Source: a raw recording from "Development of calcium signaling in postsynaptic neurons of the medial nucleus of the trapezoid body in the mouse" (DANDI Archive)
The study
The medial nucleus of the trapezoid body (MNTB) is an auditory brainstem relay of glycinergic neurons, each driven by a giant glutamatergic synapse, the calyx of Held. The authors image calcium in slices from mice aged one day to three weeks, spanning hearing onset (about day 12), during transmitter receptor agonists or electrical stimulus trains, to ask how receptor-driven calcium signalling changes with age.

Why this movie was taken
It is one of many recordings across ages and agonists, not selected for its content. A postnatal day 7 mouse slice (sex unspecified) receives NMDA, agonist of NMDA-type glutamate receptors; application time and dose are not stored. Widefield fluorescence of GCaMP (brighter when calcium rises; the raw file lists the indicator as unknown). Left: fluorescence, fixed contrast, not bleaching-corrected. Right: dF/F against the first 40 s, smoothed, with a rough linear bleaching correction fitted to the last 40 s, so slow or lasting changes may be distorted; black is -4.1%, dark grey none, white +12.3%. Motion is uncorrected: paired light and dark edges suggest movement; slowly darkening cells may be bleaching; bands or uniform shifts may be optical. 100 frames, about 6 s apart, 0 to 595 s; every second raw frame, pixels binned 4x4. Scale unrecorded; view may be rotated or mirrored.

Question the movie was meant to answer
Does calcium in MNTB neurons change when NMDA is applied at this age, and if so when, in which cells and for how long?

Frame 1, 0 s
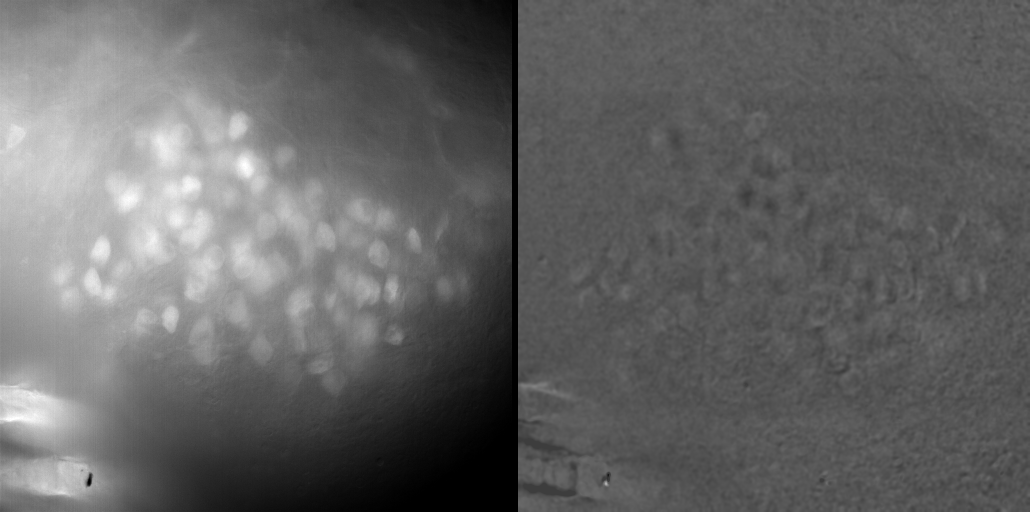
The MNTB principal neurons appear as a packed field of rounded GCaMP-filled cell bodies, with dim fibrous tissue around them. Each normally receives one calyx of Held, a giant glutamatergic terminal from the cochlear nucleus, and turns that excitation into glycinergic inhibition of other auditory brainstem nuclei. At postnatal day 7 the ear canals are still closed, and in other work NMDA receptors at this synapse are reduced only around hearing onset (PMC6961283). Bath or local NMDA would open these calcium-permeable channels directly, but magnesium blocks the postsynaptic receptors at rest (PMC5541344), which limits entry unless the membrane depolarises. A rise could therefore combine receptor influx, voltage-gated calcium channels and released stores.

The neurons now look quiescent, with no soma clearly above its surroundings. Cells and cell-free tissue alike sit about 1.5% above their first-40-s level, as expected if the whole field is at the start of a fade such as bleaching or lamp drift. A few neurons in the upper part lack this excess and so look darker than their neighbours, although they are not below their own baseline. Small spontaneous calcium fluctuations or focus drift could do this, and the thin paired edges on other somata suggest movement. Differences in raw brightness between cells probably reflect indicator expression and depth as much as resting calcium. The bright structure at the edge is probably a pipette or electrode.

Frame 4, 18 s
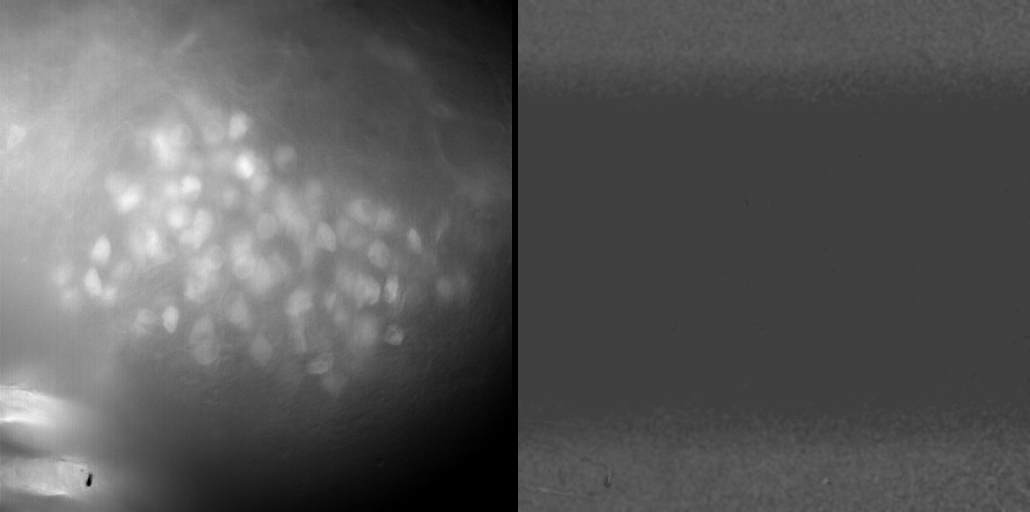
The MNTB neurons stay at rest, with no soma or group of somata producing a calcium rise over these 18 s, so either NMDA has not reached them or it has not yet opened enough receptors to matter. The raw GCaMP pattern is unchanged. Neurons and cell-free tissue fade together by about 1.5%, and the broad bands that brighten and dim also span both, which points to bleaching, illumination or camera readout rather than calcium.

The almost featureless dF/F across the nucleus at 18 s is not extra evidence of silence: this frame probably supplies the baseline value itself, as the middle of the first 40 s would if the signal were drifting steadily.

The few upper neurons that began darker than their neighbours blend in again because the neighbours fade to meet them, while the paired edges on other somata also disappear. That makes slow fading with tissue or focus drift more likely than the spontaneous calcium fluctuations I suggested earlier.

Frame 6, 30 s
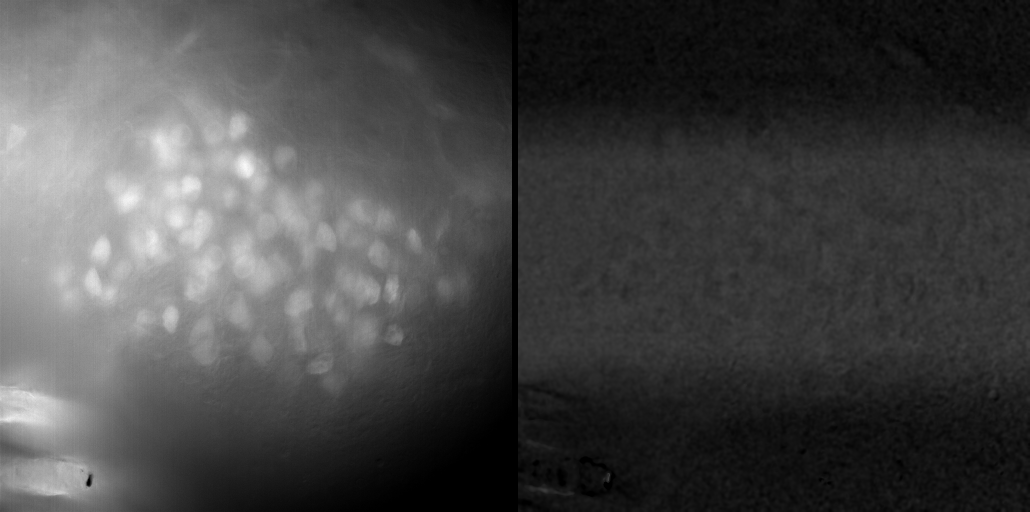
The MNTB neurons remain at rest, with no soma rising above its surroundings between 18 and 30 s, so there is still no sign of NMDA receptor-driven calcium entry. The slight darkening across the nucleus, and the stronger darkening above and below it, run through neurons, cell-free tissue and the pipette-like structure alike. They are therefore probably optical rather than a fall in calcium. Faint paired edges on a few somata fit small residual movement.

This quiet is plausible for a slice at this age. In other work, bursts in the MNTB before hearing onset are driven by spontaneous activity in the cochlea, which a slice has lost. Without that calyceal drive, the neurons probably stay near resting potential, where magnesium blocks most NMDA receptors. A widefield signal sampled every 6 s could still miss brief or small calcium transients, so I can rule out only a sustained or widespread rise.

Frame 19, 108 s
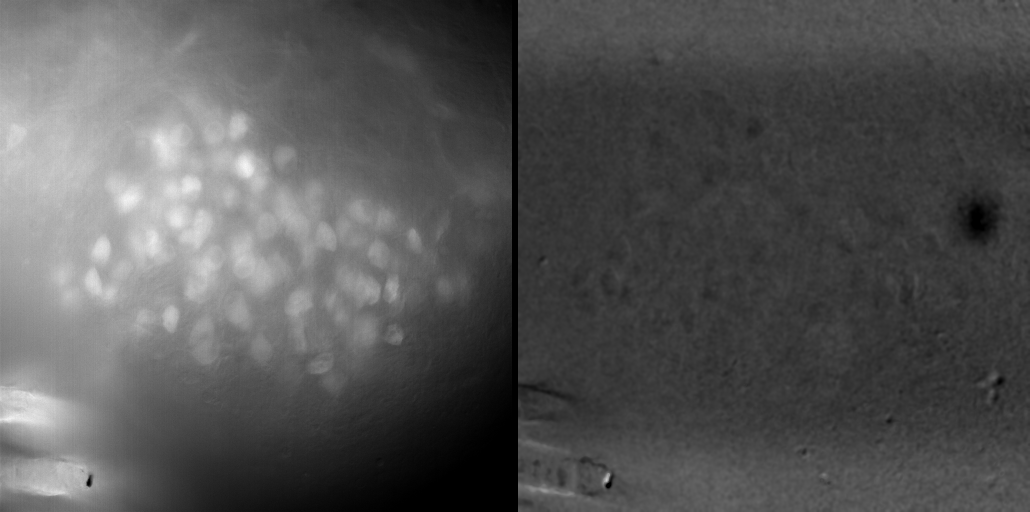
The MNTB neurons still show no widespread calcium rise by 108 s, so NMDA has either not arrived or not yet overcome magnesium block enough to register. The whole-field bands reverse direction between frames, in cells and cell-free tissue alike, confirming that they are optical. Paired edges on somata strengthen around 42 to 54 s and then weaken, as expected from a small tissue shift.

Two local changes do persist. Beside the nucleus's outlying somata, a round, blurred patch loses fluorescence from about 84 s and deepens through 108 s. No sharply focused neuron lies there, so an out-of-focus particle above the slice is a likely cause; a deep cell losing calcium or leaking GCaMP is possible but less supported. Among the neurons on the opposite flank from the fibrous tissue, a very faint, diffuse brightening lasts from 84 to 108 s. It could be an early rise in a deep neuron, but is too weak to call a response.

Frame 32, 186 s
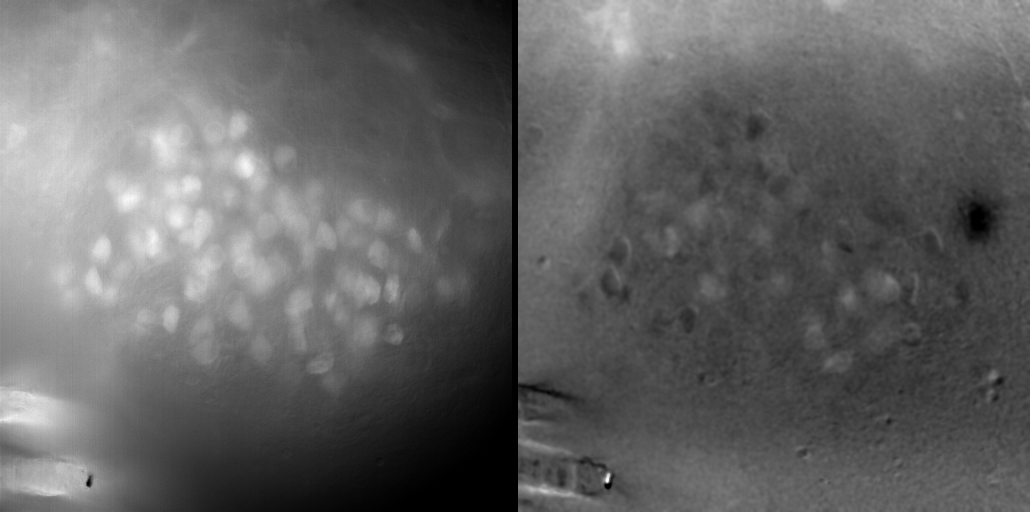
The first calcium rise consistent with NMDA has begun, and it reaches tissue around the MNTB before the principal neurons themselves. At 174 s the tissue bordering the nucleus's upper and fibrous flanks brightens diffusely, following the nucleus's contour rather than the straight optical bands. By 186 s it is brighter, and a subset of somata has risen a few percent, most clearly a cluster on the flank opposite the fibrous tissue, plus scattered central cells.

The early diffuse signal probably comes from GCaMP-filled processes and out-of-focus cells, though swelling or scattering changes could contribute. NMDA may reach the surroundings first, or the MNTB neurons may need more depolarisation to relieve magnesium block. Differences in receptor number, depth or resting potential could explain why only some somata respond.

Several edge and upper somata slowly darken from about 132 s, many with paired rims, which favours tissue or focus drift over falling calcium. The faint brightening at 84 to 108 s did not clearly persist, so it was probably not the onset.

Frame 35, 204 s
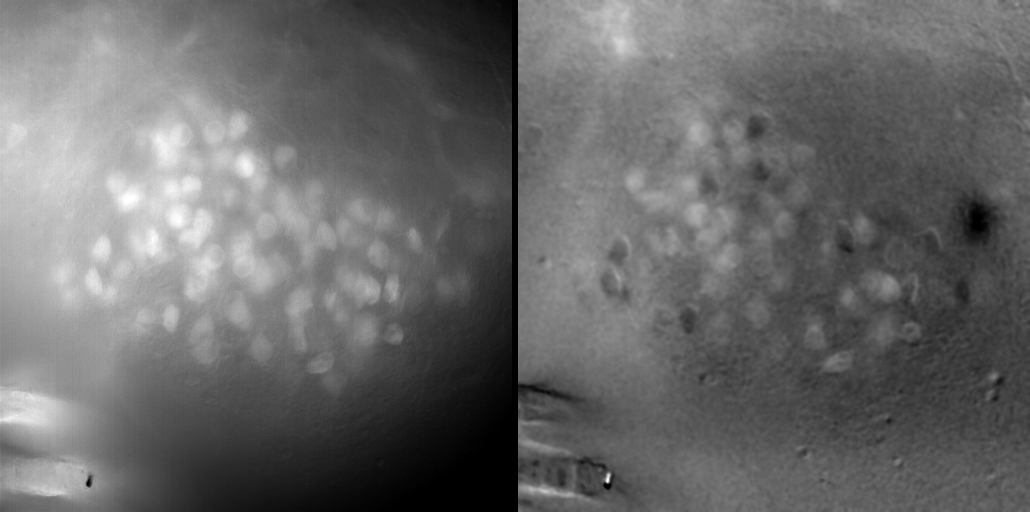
The calcium rise is now recruiting MNTB principal neurons across the nucleus. The somata in the upper half and the part nearest the fibrous tissue, mostly flat at 186 s, appear faintly by 192 s and strengthen through 204 s, each with its own rounded outline. That cell-by-cell pattern favours calcium over optical banding. The cluster on the opposite flank, which led, stays elevated but gains less.

Such staggered, slow recruitment probably reflects NMDA building up in the slice while neurons depolarise, which relieves magnesium block and may add voltage-gated calcium entry. The frames cannot separate these sources.

A minority of somata stay dark beside rising neighbours. Several are bright, sharply outlined cells that had been fading since before the response, so they show no detectable gain of their own; they could be damaged cells near the slice surface, or cells with few active NMDA receptors. The tissue has shifted by only a small fraction of a soma's width, so movement explains their paired rims better than a hidden response.

The diffuse signal above the nucleus holds and that beside the fibrous flank still grows, to about 4%, while the nucleus as a whole has reached only about half that. This strengthens the view that surrounding tissue, or deep cells within it, responds ahead of most principal neurons.

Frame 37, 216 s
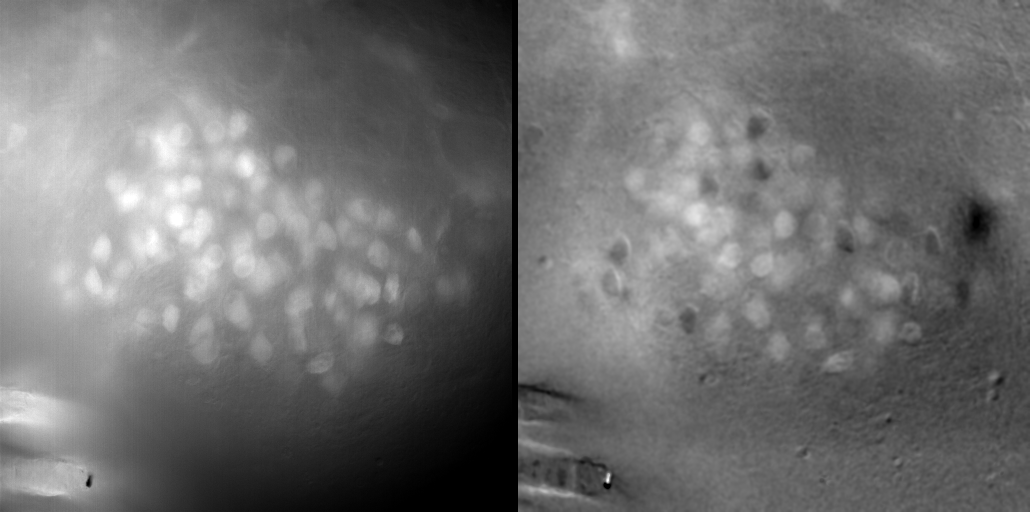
MNTB principal neurons are still being recruited, now mainly in the nucleus's centre and along its lower border. One central soma, barely visible in dF/F at 204 s, is strongly elevated by 210 s. A neighbour and a soma on the lower border go from almost nothing to a faint outline and then a filled cell body by 216 s. They keep rising while the tissue below darkens and recovers in an optical band, so the gain belongs to the cells.

The population responds slowly, but these individual neurons climb within about 6 to 12 s. Such abrupt, staggered onsets would fit each cell depolarising enough to relieve magnesium block, so that NMDA receptor current reinforces itself and probably opens voltage-gated calcium channels.

Beneath these single-cell onsets, the diffuse signal advances across the nucleus. The fibrous flank has already levelled off near 4%, the centre doubles from about 2 to 4%, and tissue towards the opposite flank lags. This graded advance favours uneven NMDA arrival, or activity spreading through deeper cells and processes, as a contributor. The early-responding somata on the opposite flank break that order: they rose ahead of the tissue around them and now keep their lead while both gain. The dark, rimmed somata still show no rise of their own.

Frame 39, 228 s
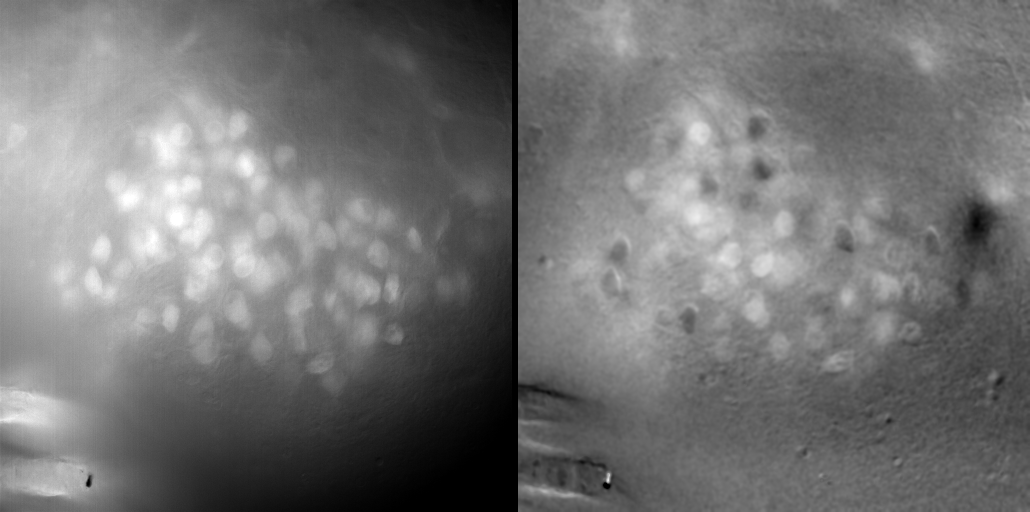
The MNTB response is now diverging from cell to cell: the nucleus as a whole is still gaining calcium, but some principal neurons stand out more while others lose their lead over their surroundings. Several central somata and one near the upper end are brighter at 228 s than at 216 s, and a faint soma emerges on the upper side of the early-responding flank. Meanwhile, a lower-border soma, an outlying soma on the upper border and part of the early cluster become less distinct from the tissue around them.

These fading cells do not clearly get dimmer in total. Widefield light from deeper cells and processes is rising over them, so their own calcium has probably levelled off or fallen slightly rather than collapsed. With NMDA probably still present, that could reflect receptor desensitisation, calcium-dependent inactivation or extrusion catching up with entry. The whole-field optical dip at 222 s cannot explain opposite changes in neighbours.

Outside the nucleus, a diffuse patch well away from it brightens from about 216 s, perhaps deeper cells or processes responding. Another, beside the dark, blurred patch, climbs steadily as the wider tissue rise reaches it, although that object may also be moving. The rimmed somata remain dark.

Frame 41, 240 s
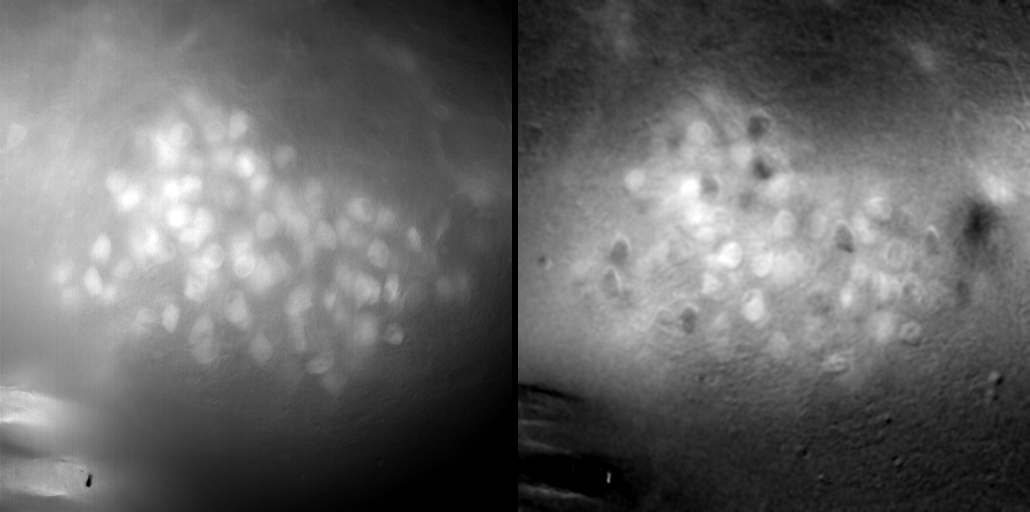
The MNTB nucleus is still gaining calcium overall while individual principal cells take turns standing out, so the response is active without being synchronous. The upper-end soma that was bright at 228 s begins to fade into its neighbours by 240 s, and a central soma also loses contrast. The outlying upper-border soma has now merged with its surroundings. Meanwhile, a central soma beside the fading one keeps gaining, and two or three somata on the upper side of the early-responding flank become distinct from 234 s.

The diffuse brightening of the nucleus is a real part of the response: the centre climbs steadily from about 5.6 to 7.3% between 228 and 240 s. Only the sharp contrast at 240 s with dark tissue above and below, and with the pipette-like structure, is optical. The diffuse gain probably comes from out-of-focus neurons and processes, so I judge each soma against its immediate surroundings.

For the cells that lose ground, soma-specific elevations of only tens of seconds suggest that clearance or receptor inactivation soon catches up with entry. Falling drug concentration is less likely while the nucleus as a whole is rising. The rimmed dark somata remain without a rise of their own.

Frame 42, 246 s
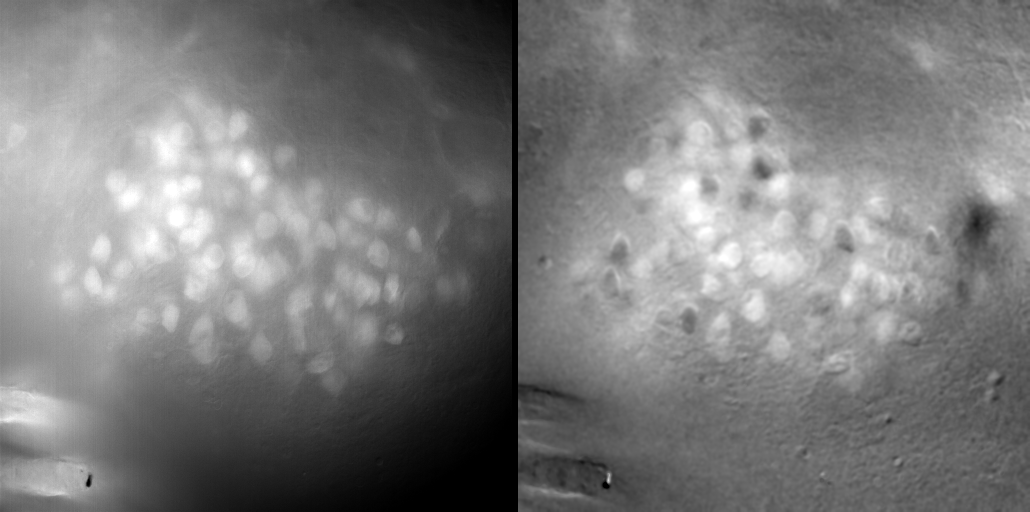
MNTB principal neurons are still switching on one by one, now along the nucleus's lower border and its fibrous flank. Between 240 and 246 s, two lower-border somata go from faint smudges to filled cell bodies. A soma beside the dark, rimmed pair on that flank also emerges, and another in the upper centre sharpens out of diffuse signal. They gain against their immediate surroundings, so the optical band recovering below the nucleus is not the main cause.

The strongest central neurons barely change, consistent with sustained entry balanced by clearance. At least one of the lower-border neurons is the same cell that stood out at 216 s and lost its lead by 228 s; the fibrous-flank soma had also brightened weakly around 204 to 210 s. Their renewed rise argues against lasting receptor inactivation and favours repeated depolarisation, perhaps through voltage-gated channels or network input. Because the diffuse signal kept growing between the two rises, how far calcium fell in that gap is uncertain. The rimmed somata remain dark, even beside the newly responding one.

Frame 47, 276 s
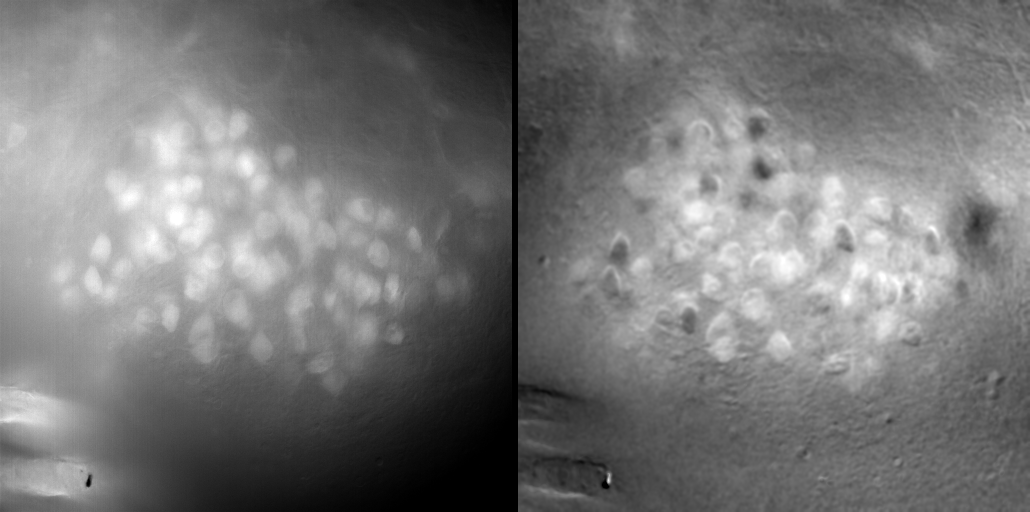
The MNTB response reaches its population peak and then tips: the nucleus's average calcium signal tops out near 258 s, about 9% above its level before the response. Principal neurons in its upper and fibrous parts then begin to lose calcium, while the opposite flank goes on climbing to 276 s. A soma on the upper border between the centre and that flank brightens from 252 s, stands out by 258 to 264 s and stays high; it had shown a weaker rise around 216 s. Somata and the tissue between them farther along the flank strengthen more gradually. On the lower border, two somata remain elevated for about 30 s.

Meanwhile, an outlying fibrous-side soma and several central ones fade towards their surroundings. The side reached first by the diffuse rise is also the first to decline, as if one slow wave of receptor activation were passing across the slice. Uneven NMDA delivery could produce this, as could each region's balance of depolarisation, NMDA receptor inactivation and calcium extrusion. Bright crescents are sharpening along the same side of many somata, however, so tissue movement may exaggerate some losses. The rimmed dark somata still do not respond.

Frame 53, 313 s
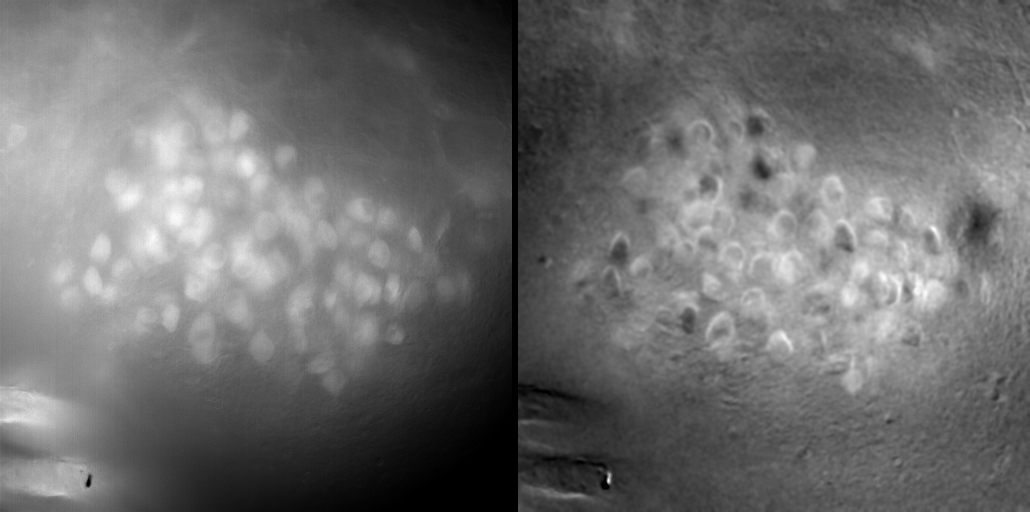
The MNTB response is now declining in most of the principal neurons that led the centre and lower border, while a few cells at the nucleus's edge gain calcium late. Two lower-border somata that were filled at 276 s lose their interior signal gradually from about 288 s, and several central cells follow, leaving outlines. Extrusion and mitochondrial uptake, receptor inactivation or falling NMDA could each explain this.

Against that trend, an isolated soma on the upper border climbs within about 12 s to a peak near 288 s and has lost nearly half of that gain by 313 s. It is not a newcomer: the same cell showed a weaker rise from about 198 to 222 s and had merged with its surroundings by 240 s. A second, larger rise in one neuron fits renewed depolarisation rather than a single delayed arrival of NMDA. A soma at the lowest tip emerges from about 288 s and persists. Farther along the early-responding flank, signal is sustained rather than falling. The upper-border and lowest-tip cells also brighten in raw fluorescence, so these gains are not just a baseline effect.

The remaining crescents lie mostly on one side, which favours tissue shift, though more complete rings could include NMDA-induced swelling. Movement may therefore exaggerate the interior losses. The rimmed dark somata still show no rise.

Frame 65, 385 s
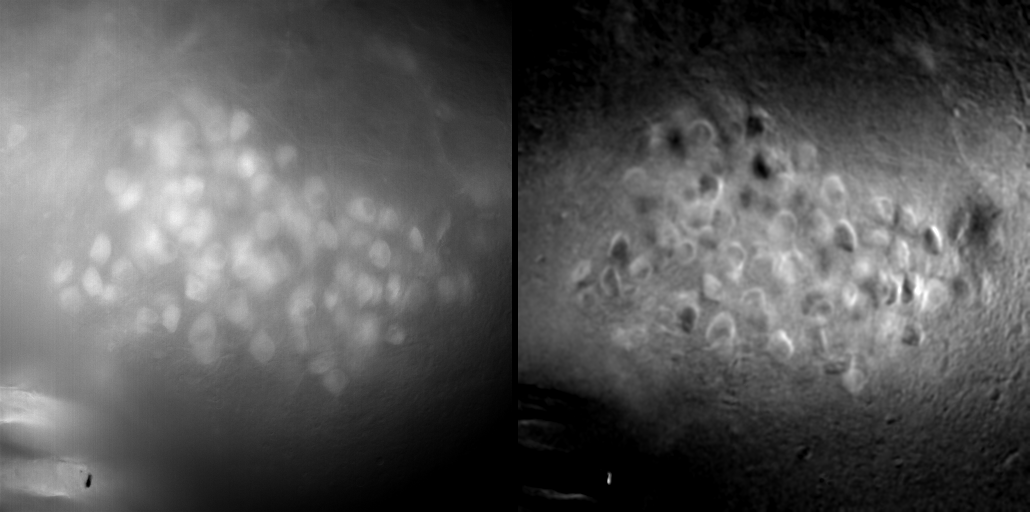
The MNTB neurons are settling out of the response slowly and incompletely, and I see no clear new recruitment after 313 s. The isolated upper-border soma fades into its surroundings, and several central somata dim gradually, leaving outlines. The soma at the lowest tip stays filled through about 361 s, then weakens slightly, while the early-responding flank keeps the strongest remaining signal.

A decline over tens of seconds, without the cell-by-cell switching seen earlier, probably means extrusion and mitochondrial uptake now exceed entry, as NMDA falls or receptors inactivate. Residual elevation could reflect continuing entry or slow clearance, but bleaching correction makes its size uncertain. The sudden darkening above and below the nucleus at 385 s is optical.

Paired edges sharpen steadily, especially on that flank, so tissue is still shifting or perhaps swelling, and its dark interiors are not reliable calcium losses. The blurred patch beside the nucleus becomes irregular, favouring a drifting out-of-focus particle over a cell. The rimmed dark somata still do not respond.

